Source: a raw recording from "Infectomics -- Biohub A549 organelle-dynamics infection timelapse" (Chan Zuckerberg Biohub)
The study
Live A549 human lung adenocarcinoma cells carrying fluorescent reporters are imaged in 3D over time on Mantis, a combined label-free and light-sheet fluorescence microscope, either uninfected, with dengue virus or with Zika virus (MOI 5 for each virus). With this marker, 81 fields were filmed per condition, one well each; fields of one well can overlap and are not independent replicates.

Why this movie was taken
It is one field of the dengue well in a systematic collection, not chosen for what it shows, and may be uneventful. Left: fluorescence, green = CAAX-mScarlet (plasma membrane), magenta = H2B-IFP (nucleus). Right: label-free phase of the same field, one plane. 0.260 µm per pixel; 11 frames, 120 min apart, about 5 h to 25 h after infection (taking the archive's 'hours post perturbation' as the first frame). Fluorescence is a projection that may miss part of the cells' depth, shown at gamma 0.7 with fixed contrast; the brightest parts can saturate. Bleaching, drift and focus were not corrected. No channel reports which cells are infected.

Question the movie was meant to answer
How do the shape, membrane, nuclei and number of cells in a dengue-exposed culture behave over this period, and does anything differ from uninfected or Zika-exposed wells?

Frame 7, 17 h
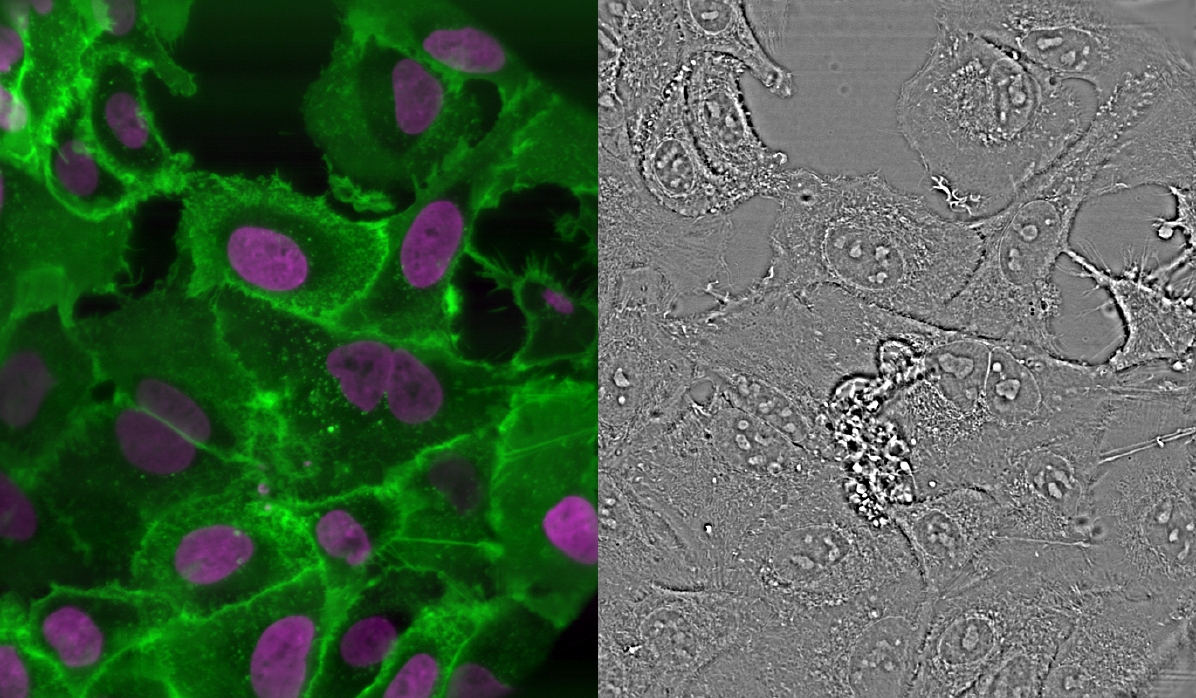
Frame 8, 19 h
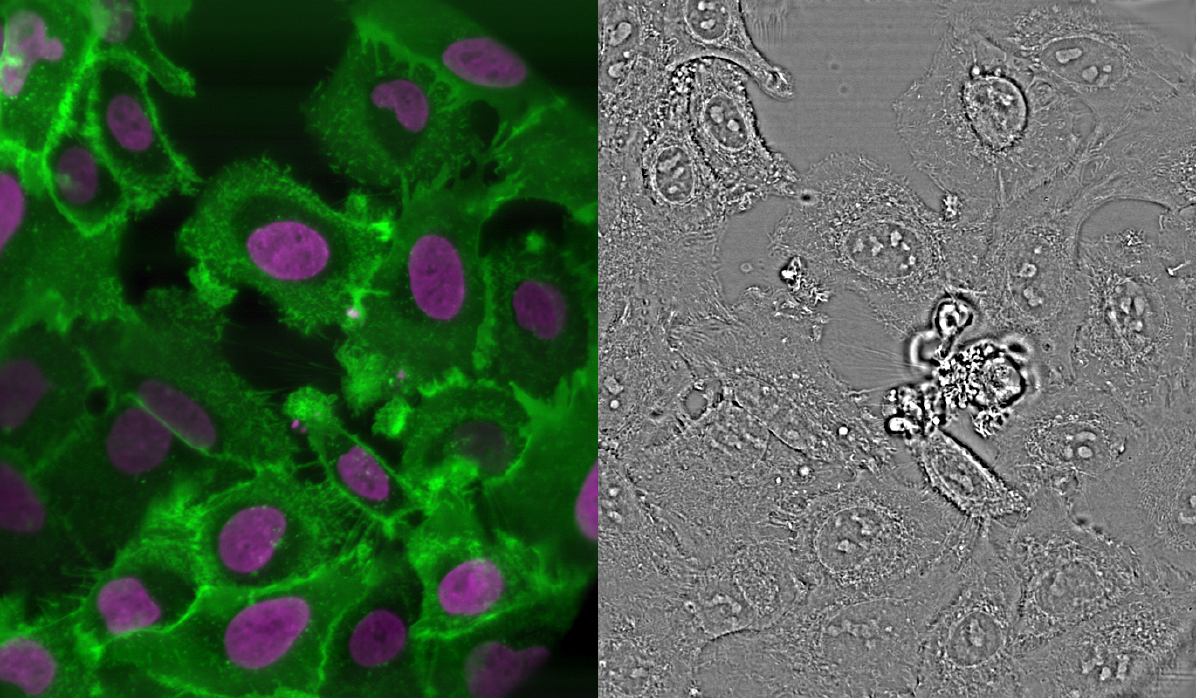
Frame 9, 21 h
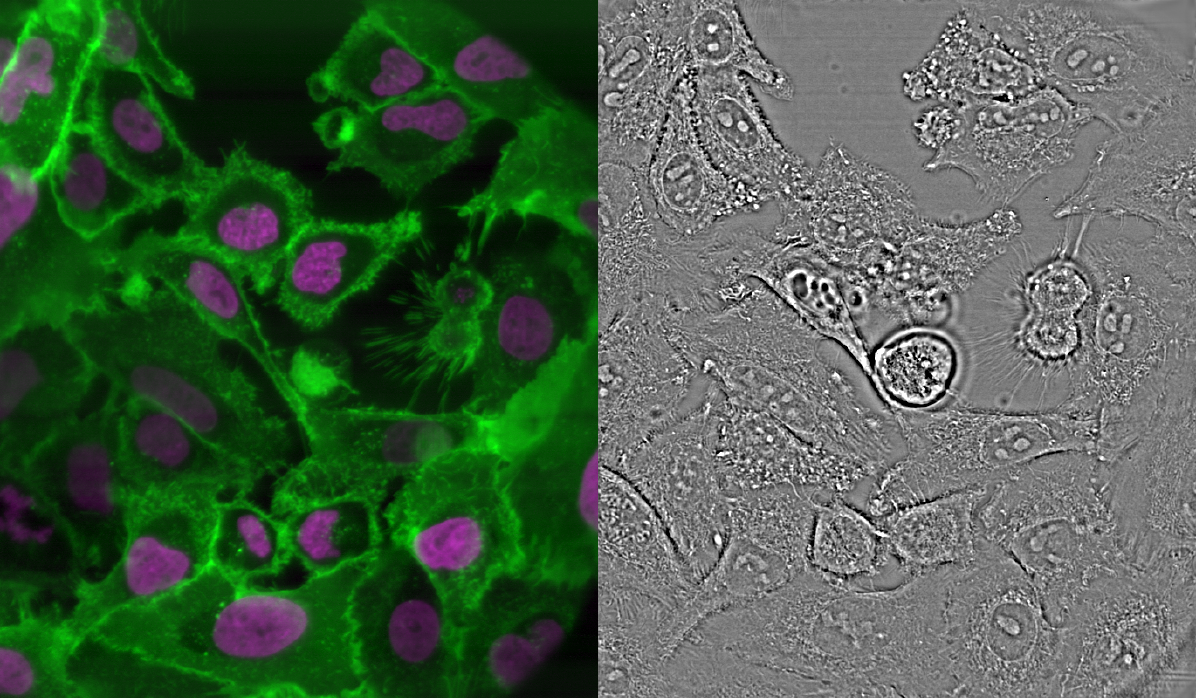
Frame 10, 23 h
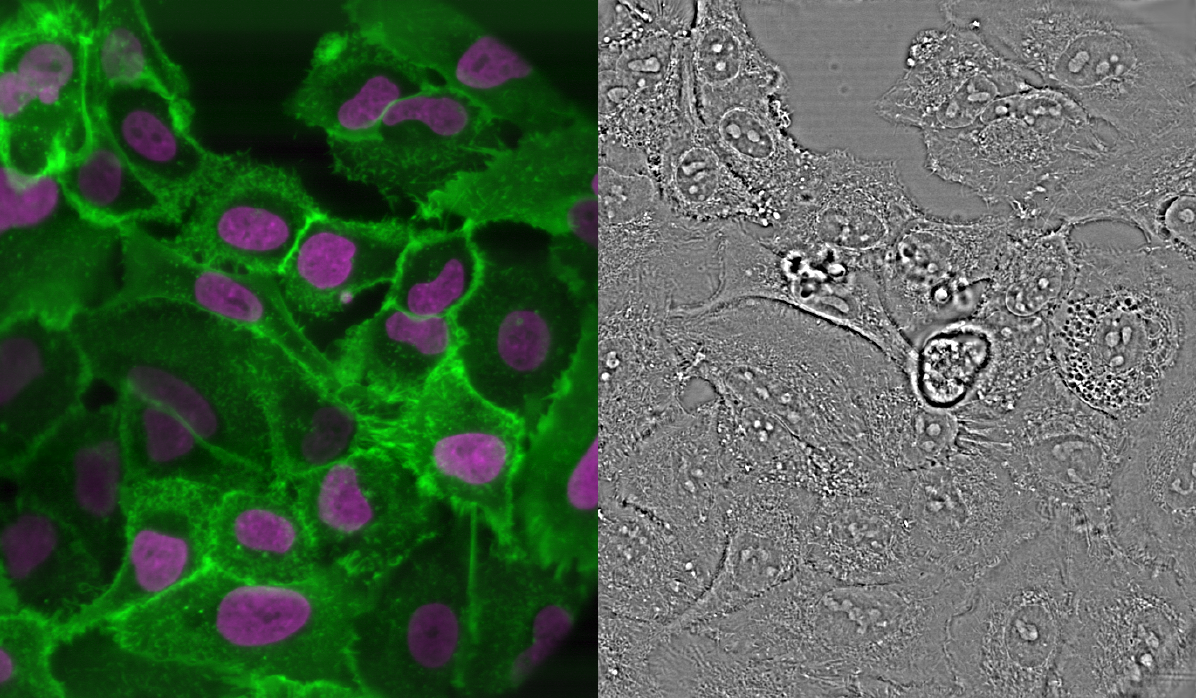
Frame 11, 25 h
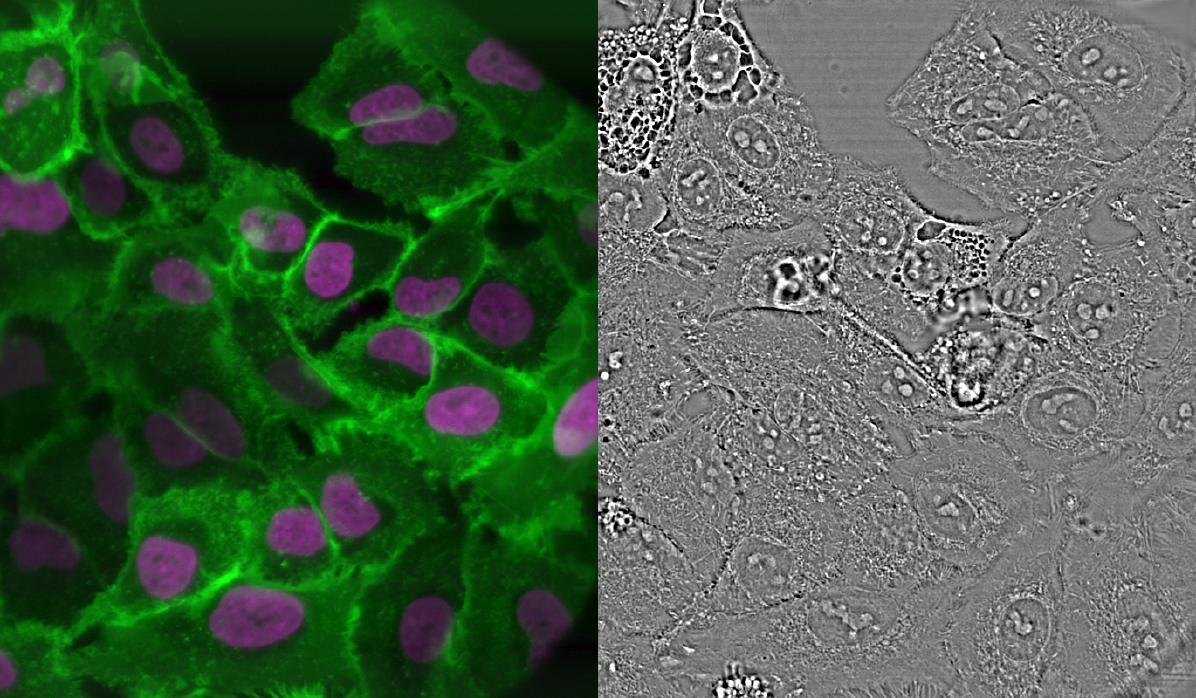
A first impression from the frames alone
One cell seems to pass through two reversible crises: contraction with a shrunken nucleus, recovery, then vacuolation and clearance. The notes treat the spiky contracted cell (17 h) and the vacuolated cell (23 h) separately, but position suggests they are the same cell. A broad cell with a large, dim nucleus holds this place from 9 to 15 h. At 17 h it is a spiky remnant with a very small nucleus, beside bare substrate. At 19 h a larger nucleus lies at the same spot, and it stays close by at 21, 23 and 25 h. The cell fills with phase-dark vacuoles at 23 h and has largely cleared them by 25 h. If identity holds, earlier contraction could mark a stressed cell hours before it vacuolates. Collapse and recovery of nuclear projected area within two frames is also unusual, and would fit loss of spreading tension, osmotic volume loss or partial detachment. Nothing shows that this cell is infected.

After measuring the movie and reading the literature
The "shrinking" cell was dividing; vacuoles came later
The cell that seemed to collapse and recover at 17 h was most likely finishing cell division with its sister largely outside the picture, and about six hours later one daughter filled with vacuoles that were mostly gone two hours after that.

The first reader joined two striking images of one place, a spiky cell with a tiny nucleus at 17 h and a vacuole-filled cell at 23 h, as two reversible crises of one cell. The images are real, but the first is most likely a cell division. What could not be tested comes first: there is no 3D stack, the frames are 2 h apart, and the sister cell is mostly outside the field. This is one event.

At 17 h the chromatin is a compact, striated body of 44 µm², brighter per pixel than the 15 h nucleus. A second chromatin signal, not mentioned by the reader, touches the right edge at least about 19 µm away, at that height only in this frame. Phase shows a second retracted body there and fibres crossing the bare patch. Two hours later a nucleus of 181 µm² lies nearby, growing to 235 µm² by 25 h. Its H2B is about half that measured at 9 h, while matched nuclei were steady over those hours, so bleaching is not the reason.

Four divisions with both daughters in view, three in uninfected fields and one in the Zika field, show chromatin bodies of 48-98 µm² and the same dark-edged retracted cells. The Zika pair is angular as well. One uninfected division did not show halved H2B (0.83 and 0.91), so halving is supporting evidence only. A division in this same field shows just 18 µm² of chromatin at 21 h, so the projection loses part of rounded cells. The 17 h 'shrinkage' is then condensation, division in two and probably some truncation.

The second event stands as an appearance. Dark blobs round the nucleus number 9 at 21 h, 43 at 23 h and 4 at 25 h, with nucleoli still sharp; a single phase plane leaves some doubt about clearance. Honeycomb cells occur in all four virus-exposed fields and in neither of two uninfected fields. That comparison is by eye, from one well per condition, and the uninfected fields are denser. Two other vacuolated cells that could be followed were not contracted in the two frames before; a link to division is untested.

Rounding and respreading along retraction fibres at division is established (PMC7614879). Dengue-related vacuolation is known (PMC5342458), and reversible virus-induced vacuoles are documented for BK polyomavirus (PMC11581322). The archive has no paper. What is left is one dengue-exposed cell, of unknown infection status, that seems to lose its vacuoles within two hours.

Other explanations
1) Reversible non-mitotic contraction with nuclear shrinkage from tension or osmotic loss (about 5%). For: interphase cells losing adhesion also leave retraction fibres (PMC10165398); one control division did not show halved H2B. Against: second H2B body in the same frame, compact striated chromatin, slow nuclear regrowth.

2) Truncation of a flat interphase nucleus as the whole explanation (about 1%). Truncation does occur here and probably lowers the 17 h integral. Against: the body is brighter than the 15 h nucleus (mean 131 against 90) and phase shows no large nucleus there.

3) Death and replacement, or another cell moving in (about 1%). Against: no debris, and a nucleus lies within about 20 px two hours later. Not excluded without finer time steps.

4) Vacuole clearance is a focal-plane change (about 12%). Against: sharp nucleoli, unchanged nuclear contrast. For: one plane only.

5) The first event predisposed the cell to vacuolate (about 5%). n = 1 and untestable here. Two vacuolated cells that could be followed (dengue 004006 and 002003) were flat and not contracted at 21-23 h. The two Zika vacuolated cells were not tracked back, and daughters of other divisions were not followed systematically.

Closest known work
Nearest, opened: PMC7614879: mitotic cells round up leaving retraction fibres and daughters respread into the mother's footprint. Same behaviour; differs in cell line (MCF10A) and has no virus. Nothing about the 17 h event is left as new.

PMC10165398 (opened): interphase detachment resembles mitotic rounding; basis for rival 1. Differs: Accutase-treated HeLa.

PMC5342458 (opened): review; vacuolization can be transient or irreversible; dengue and West Nile virus induce vacuoles, presumably from the ER. Same kind; the passages read do not describe reversal with dengue.

PMC11581322 (opened): transient virus-induced vacuoles in BK polyomavirus-exposed kidney cells. Same reversibility; different virus and cells, hours to a day.

PMC9555206 (abstract only): Zika-induced vacuoles in neural progenitors.

PMC9640912 (abstract only): live ER reporter in dengue infection; no clearance mentioned.

Left as possibly new: loss of vacuoles within 2 h in one dengue-exposed cell.

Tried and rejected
Whole-field dark-blob counting did not separate conditions: it found the known 23 h cell (48 per window) but also fired on debris and on a dividing pair in an uninfected field (55). I used inspected crops and sheets and a local annulus, so the field comparison is by eye, not blind. The uninfected fields were inspected large only at 21-25 h and are denser, so density is a confounder.

Corrected on review: the neighbour with steady H2B (995, 994, 945 over 15-19 h) is not a non-dividing cell; it divides at 21 h. I replaced it with ratios over matched nuclei. I also dropped a claim that daughters of other divisions do not vacuolate, which I had not measured.

H2B at 17 h was not used as DNA content. The sister could not be measured; the edge nucleus at 21-25 h may be it, unproven. No H2B saturation. Not opened: uninfected 000000, dengue 001004 and 004000.

